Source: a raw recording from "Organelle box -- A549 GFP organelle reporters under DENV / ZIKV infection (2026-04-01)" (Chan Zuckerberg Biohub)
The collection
Live A549 human lung adenocarcinoma cells, each well carrying one GFP-tagged organelle marker (SEC61B, TOMM20, EEA1 or CLTA), were imaged in 3D every 6 hours on a spinning-disk confocal, either uninfected or infected with Dengue or Zika virus. It records organelle reporters over time with and without infection. With CLTA there are 17 uninfected, 18 Dengue and 17 Zika fields, two wells per condition.

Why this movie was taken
It is one uninfected control field (well D2), not chosen for what it shows. Left: GFP-tagged CLTA, a marker for clathrin-coated vesicles, as a maximum projection that may not span the whole cell depth. Right: label-free phase of the same field, one plane, reconstructed from brightfield. There is no nuclear, membrane or infection channel. Only 4 frames: 0, 6, 12 and 18 h after the first frame; filming began a few hours after virus was added to the infected wells. Scale 0.352 µm per pixel. GFP is reduced in size, with fixed contrast and gamma 0.7; the brightest parts can saturate. Bleaching, drift and focus are uncorrected, and cells can move, divide or detach unseen between frames.

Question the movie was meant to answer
Without virus, how do the CLTA signal's distribution and brightness, and the cells' shape, number and position, compare across the four time points, if they differ at all?

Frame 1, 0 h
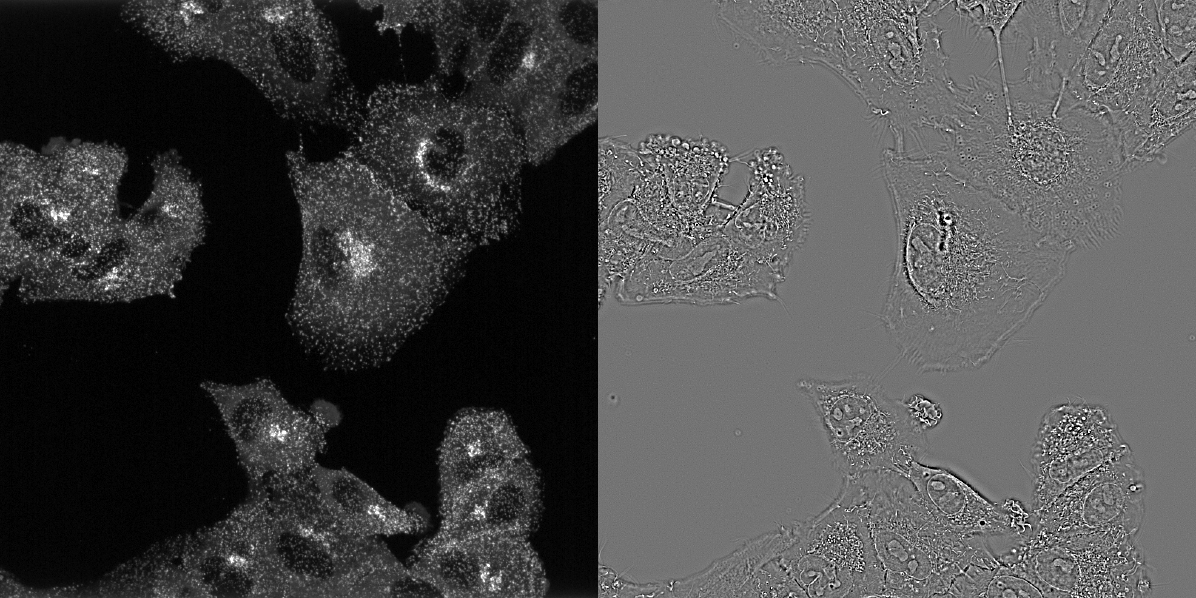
These A549 lung epithelial cells carry GFP on clathrin light chain A, which rides on the heavy chain in three-legged triskelia. Triskelia assemble into coats at the plasma membrane, where they pinch off endocytic vesicles, and on the trans-Golgi network and endosomes, where they sort cargo such as lysosomal enzymes. In other cells a coated pit lasts about a minute and a flat plaque several minutes [PMC2731173], so frames six hours apart cannot follow vesicles, only the balance between coat pools. Dengue and Zika commonly enter cells by clathrin-mediated endocytosis; this uninfected field shows how that machinery and the cells drift without virus.

At the start, the cells hold clathrin in its usual interphase places, though nothing here reports cargo uptake. CLTA puncta cover each cell out to its free margins, probably mostly surface pits and peripheral endosomes, while a dense cluster beside most nuclei fits trans-Golgi and recycling endosome coats. In one upper cell this cluster curves around the nucleus. The fainter haze between puncta is probably unassembled triskelia; nuclei exclude it, and puncta over them lie above or below in the projection.

The cells form spread islands covering about half the field, so they have room to migrate and divide. In the left island, two cells facing each other across a notch have thick, beaded edges, probably blebs. Two granular bodies beside the lower island have diffuse CLTA and few bright puncta. At about 10 µm they are smaller than neighbouring nuclei, so they are probably blebs or shed fragments, possibly from dying cells.

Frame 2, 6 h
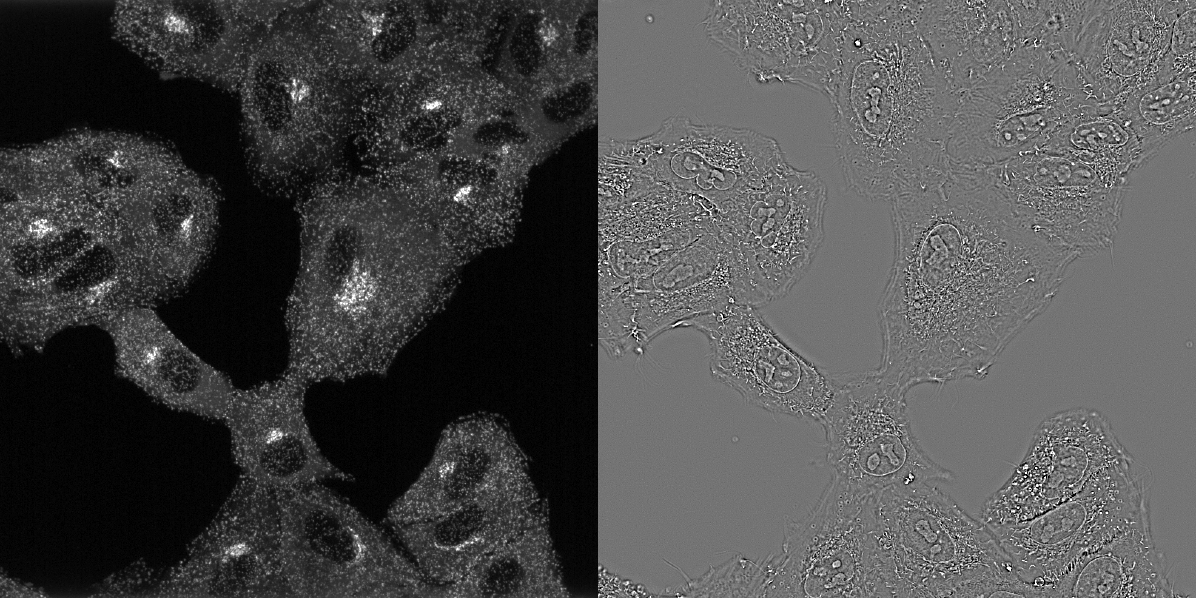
The cells have migrated and spread, joining islands that were separate and raising their coverage from about half to about 60% of the field. Two elongated cells now link the left island to the lower one, and the lower of them also touches the large central cell. They probably crawled out of the lower island: the two cells at its tip have gone, and their nucleolar patterns resemble those of the bridging pair, which would mean moves of roughly 25-35 µm. Intermediate positions were not filmed.

The left island has closed its notch, and the two cells with beaded edges there have been replaced by, or more likely have become, flat cells with lobed nuclei and a smooth, thin margin. They probably flattened as actin-driven protrusions and new adhesions advanced. Their CLTA puncta are slightly dimmer and less dense but not measurably smaller. Coats spread over a thinner cell would overlap less in projection, but puncta dim by about a tenth in other uninfected fields too, so bleaching or another shared cause could contribute.

Most visible nuclei still have a perinuclear CLTA cluster, so the balance of coat pools is broadly kept. Where the curved cluster lay, several smaller cells now hold compact ones, through division or rearrangement. Both granular bodies are gone, probably detached or broken up.

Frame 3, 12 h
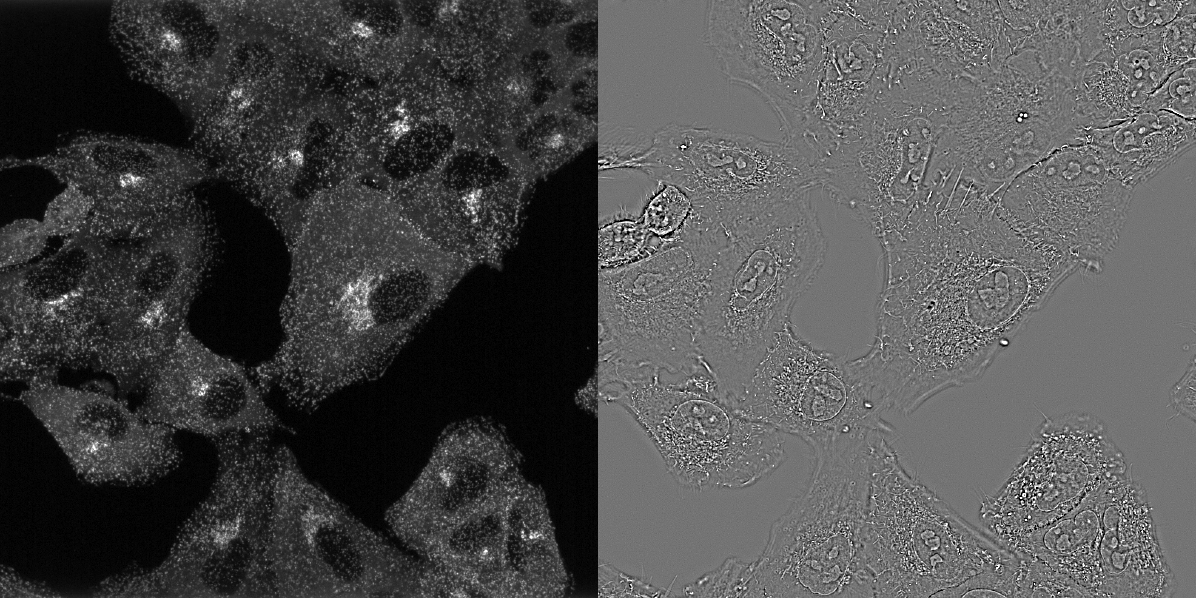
The cells keep migrating and exchanging contacts, and now cover about two-thirds of the field. A stretched cell joins the left island to the upper sheet, enclosing a pocket of bare substrate of about 1,500 µm², while the left island loosens and new gaps open between its cells. Both bridging cells have probably moved up against that island's lower edge: two neighbours there have nucleoli like theirs, and the one further left has spread a broad margin onto open substrate.

In the large central cell the nucleus has moved about 27 µm, swinging roughly a quarter turn around the CLTA cluster, while the cluster has moved only about 3 µm. The trans-Golgi probably stays near the centrosome as the nucleus shifts.

In the left island, two thick, compact bodies joined by a narrow neck have bright CLTA haze, fewer bright puncta than their neighbours, no clear cluster and no clear nuclear void. They lie where one of a pair of large nuclei was at 6 h, and that nucleus is no longer seen, so they are probably daughters finishing division. In other cells the Golgi disperses in mitosis and reassembles at its end [PMC8834581], and clathrin-mediated endocytosis stops early in mitosis and resumes in late anaphase [PMC3924242]. Retracting, dying cells remain possible. The bodies seen at 0 h were a different case: about 47 µm apart and only about 10 µm wide, they are unlikely to have been a dividing pair. Elsewhere, peripheral puncta and perinuclear clusters persist, so the pool balance looks unchanged.

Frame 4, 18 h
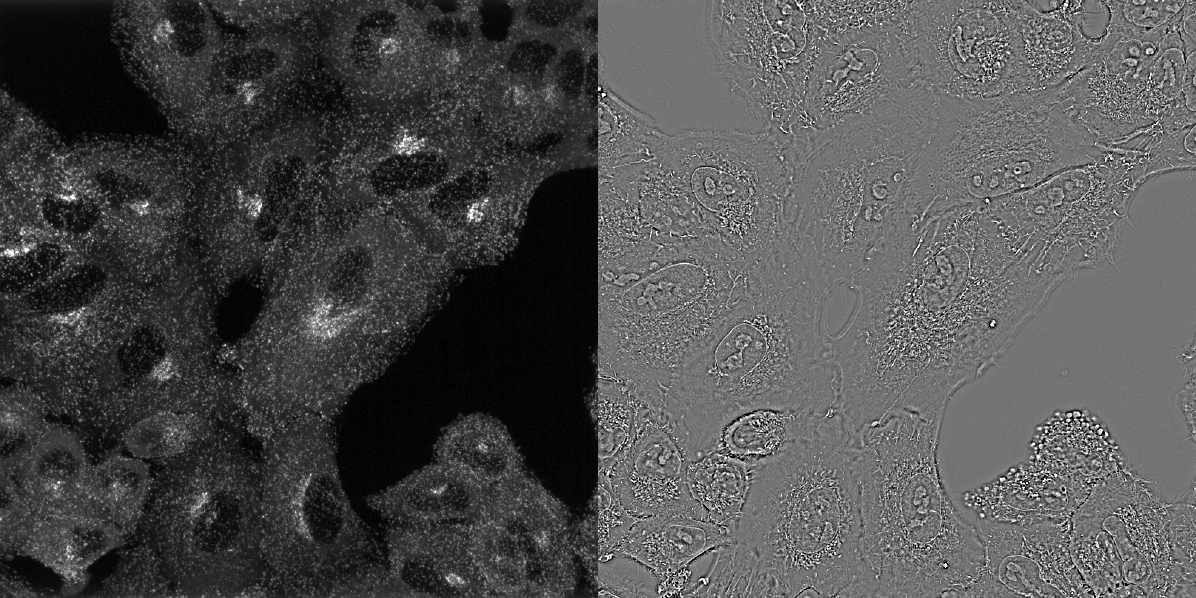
The cells have nearly closed the gaps in the left and centre of the field, raising coverage to about four-fifths; open substrate remains beside the lower-right island and at the upper left. The bare pocket has shrunk from about 1,500 to 240 µm², probably as bordering cells advanced protrusions. Smaller, compact cells now occupy the former open area at lower left; migration, division or both could have brought them there.

The two joined bodies are gone, and two flattened cells, each with a nucleus and perinuclear CLTA cluster, lie where they were. This strengthens the case for division followed by respreading, though death and replacement remain possible. In the lower-right island, two thick cells with beaded, blebbing edges now occupy ground that one cell held at 12 h, when only small beads marked its flank. Each has a nucleus and a CLTA cluster. They may be recent daughters still respreading, or one may be a shifted neighbour. In other work blebs occur in spreading and dividing cells as well as dying ones [PMC6391022], and the left island's earlier recovery also suggests that such edges need not mean death.

In the large central cell, the nucleus has moved about 20 µm and now lies diagonally beyond its cluster, but this time the cluster has moved too, by about 14 µm. Across 18 h, coverage and contacts changed more than CLTA: peripheral puncta and perinuclear clusters persist, while puncta have dimmed by about 18% and thinned out by about 12% per area, close to other uninfected fields. Compact cells show brighter haze, probably from thickness; without bleaching correction, brightness cannot establish a change in CLTA level.

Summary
In these A549 cells, CLTA marks two main clathrin pools: peripheral coats, probably mostly endocytic pits and vesicles plus endosomes, and perinuclear coats, probably trans-Golgi and recycling endosomes. Elsewhere, single coats turn over within minutes [PMC2731173], so the six-hour frames show only how these pools are maintained. At 0 h the cells form separate islands with puncta out to their margins and dense clusters beside most nuclei. By 6 h two elongated cells, probably from the tip of the lower island, bridge the islands, and the left island has replaced its beaded edges with a thin, smooth margin. By 12 h spreading cells enclose bare substrate, while two bodies joined by a narrow neck hold bright CLTA haze and fewer bright puncta. By 18 h the left and centre are nearly confluent, though open substrate remains at the right and upper left, and two flattened cells with nuclei and CLTA clusters lie where the bodies were. In the lower-right island, two beaded cells occupy ground one cell held before. Throughout, most cells keep both pools while contacts change, so migration and probable division do not visibly disrupt the overall arrangement.

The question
The movie answers partly. All four frames show peripheral CLTA puncta and compact perinuclear clusters, so distribution is broadly stable. Puncta dim steadily, by about 18% over 18 h, and fall by about 12% per area, but do not measurably change in width. Three other uninfected fields dim by 15-18%, so this is a shared trend of controls, not peculiar to this field. Bleaching, thinning of spreading cells or lower expression could explain it, so CLTA abundance is unresolved. Haze is brighter in compact cells at 18 h, probably from thickness. Shape and position clearly change: coverage rises from about 49% to 59%, 67% and 81% of the field, islands bridge by 6 h, and the pocket enclosed by 12 h shrinks from about 1,500 to 240 µm². Visible nuclei rise from roughly twenty to about thirty by eye, but entry from outside cannot be fully separated from division. One field cannot represent all uninfected cells.

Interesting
1. The large central cell's nucleus swings around its CLTA cluster, from one side at 0 h to the opposite side at 12 h, then partly back by 18 h. From 6 to 12 h it moves about 27 µm while the cluster moves about 3 µm, but in the other intervals the cluster itself moves 13-14 µm. The centrosome may hold the Golgi while the nucleus moves, but the cluster is not fixed in place. I am confident of the movement, less of the cause. Test: minute-scale imaging with centrosome, Golgi and nuclear markers, with and without dynein inhibition.

2. Beaded edges seem reversible: two left-island cells have them at 0 h but not at 6 h, and two lower-right cells have them at 18 h. Both cases are neighbouring pairs, so they may be daughters respreading after division; contractility or stress could also cause this. Confidence is moderate for reversal, since cells could have been replaced, and low for the cause. Test: faster imaging with actin, DNA and caspase reporters, and myosin inhibition.

3. The necked pair at 12 h probably records one division: one large nucleus at 6 h, two joined bodies at 12 h, two nuclei with CLTA clusters at 18 h. Its haze and missing cluster fit mitotic Golgi dispersal [PMC8834581]. The small bodies at 0 h, about 10 µm wide and 47 µm apart, look more like fragments. Confidence is moderate. Test: a DNA marker, a death dye and five-minute full-depth stacks.

